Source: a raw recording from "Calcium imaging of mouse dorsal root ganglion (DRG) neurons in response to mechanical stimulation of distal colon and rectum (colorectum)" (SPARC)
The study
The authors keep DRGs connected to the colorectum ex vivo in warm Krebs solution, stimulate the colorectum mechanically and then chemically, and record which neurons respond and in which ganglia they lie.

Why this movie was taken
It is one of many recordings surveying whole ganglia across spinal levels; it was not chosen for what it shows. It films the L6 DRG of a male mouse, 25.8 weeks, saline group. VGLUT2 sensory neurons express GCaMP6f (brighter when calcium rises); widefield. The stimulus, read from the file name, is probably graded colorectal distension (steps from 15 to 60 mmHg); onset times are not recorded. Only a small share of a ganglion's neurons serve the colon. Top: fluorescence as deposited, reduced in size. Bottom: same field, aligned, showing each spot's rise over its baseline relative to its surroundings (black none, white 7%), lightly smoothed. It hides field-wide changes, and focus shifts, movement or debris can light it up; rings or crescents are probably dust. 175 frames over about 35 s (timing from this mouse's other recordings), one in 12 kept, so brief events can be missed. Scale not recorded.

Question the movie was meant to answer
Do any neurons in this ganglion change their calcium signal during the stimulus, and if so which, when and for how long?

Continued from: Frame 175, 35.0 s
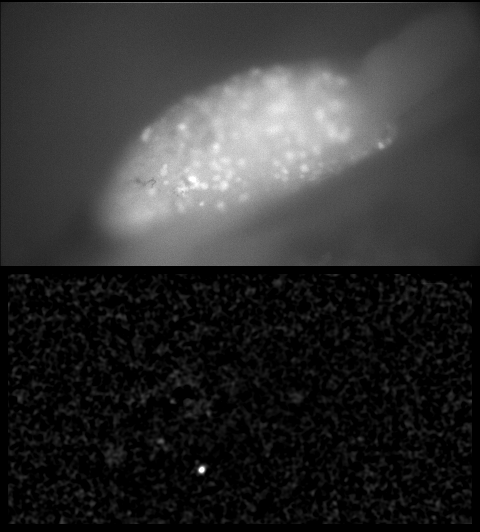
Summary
Sensory neurons of the L6 ganglion send one axon branch to the periphery and one to the spinal cord. Spikes arriving from the gut can open calcium channels in the soma, and GCaMP6f reports that entry. Most neurons stayed near baseline.

The ganglion was displaced and released four times: at about 4.9–9.3 s (barely), 11.3–16.3 s, 17.7–22.7 s and 24.2–29.3 s, increasingly far. These are probably the distension steps; a related study used 15, 30, 45 and 60 mmHg for 5 s each [PMC6513768]. A broad, probably deep soma trunkward of the early cluster rose in every step and fell within about 2 s of release. A small soma beside the early cluster burst in the first three steps and responded most in the fourth, peaking near 28.7 s. A compact far-end cell was raised in the second step and peaked at 20.9 s in the third.

The largest change, in a compact neuron near the opposite edge, did not follow the steps. It rose steeply from about 23 s, in a pause, peaked near 25.8 s, dipped by about a third, peaked again at 31–33 s and was slowly falling at 35.0 s. The early-cluster neuron was already high before the first step.

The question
Yes. At least four neurons very probably changed their calcium, and two probably followed the stimulus. The trunkward soma rose by a similar amount in the first three steps although the displacement grew more than tenfold, and took about 1 s to half-rise while the tissue jumped within a few tenths of a second, so movement alone is a poor explanation. The small soma was active almost only during steps or just after them, and the same site rose with each step in a second distension recording from this mouse. The far-end cell is a probable partial responder. The opposite-edge neuron was active from about 23 s to the end, but distension is not shown to drive it. For the early-cluster neuron, local tilt hides when activity stopped. Step times are inferred from movement, and no tracing shows which cells serve the colon.

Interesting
1. The trunkward soma answers even the first, weakest step with no clear growth, while the small soma grows most at the last. They could be low-threshold colorectal afferents, one saturating early and one coding strength. Locking to the steps: fairly sure; classes: unsure. Logged pressure, repeated and shuffled steps, and colon retrograde tracing would test this.

2. The ganglion's displacements recur at nearly the same times in the second distension recording and are absent from two recordings of mucosal flow in this mouse. Distension pulling the tissue through its nerve: confident. Spontaneous gut contraction is less likely, and the related study kept nifedipine, which suppresses it, in the bath [PMC6513768]. The pull mimics and masks calcium signals, especially at the early cluster. A calcium-insensitive reference label would separate them.

3. The opposite-edge neuron peaks after the last step ends. In a mucosal-flow recording from this mouse the soma at the same place also rose twice, stayed high for over 10 s and returned to near baseline, so lasting calcium overload in a damaged cell is unlikely. It could be spontaneously active or an afferent with after-discharge. Moderate confidence. Unstimulated recordings and nerve-conduction block would show whether its firing needs the gut.

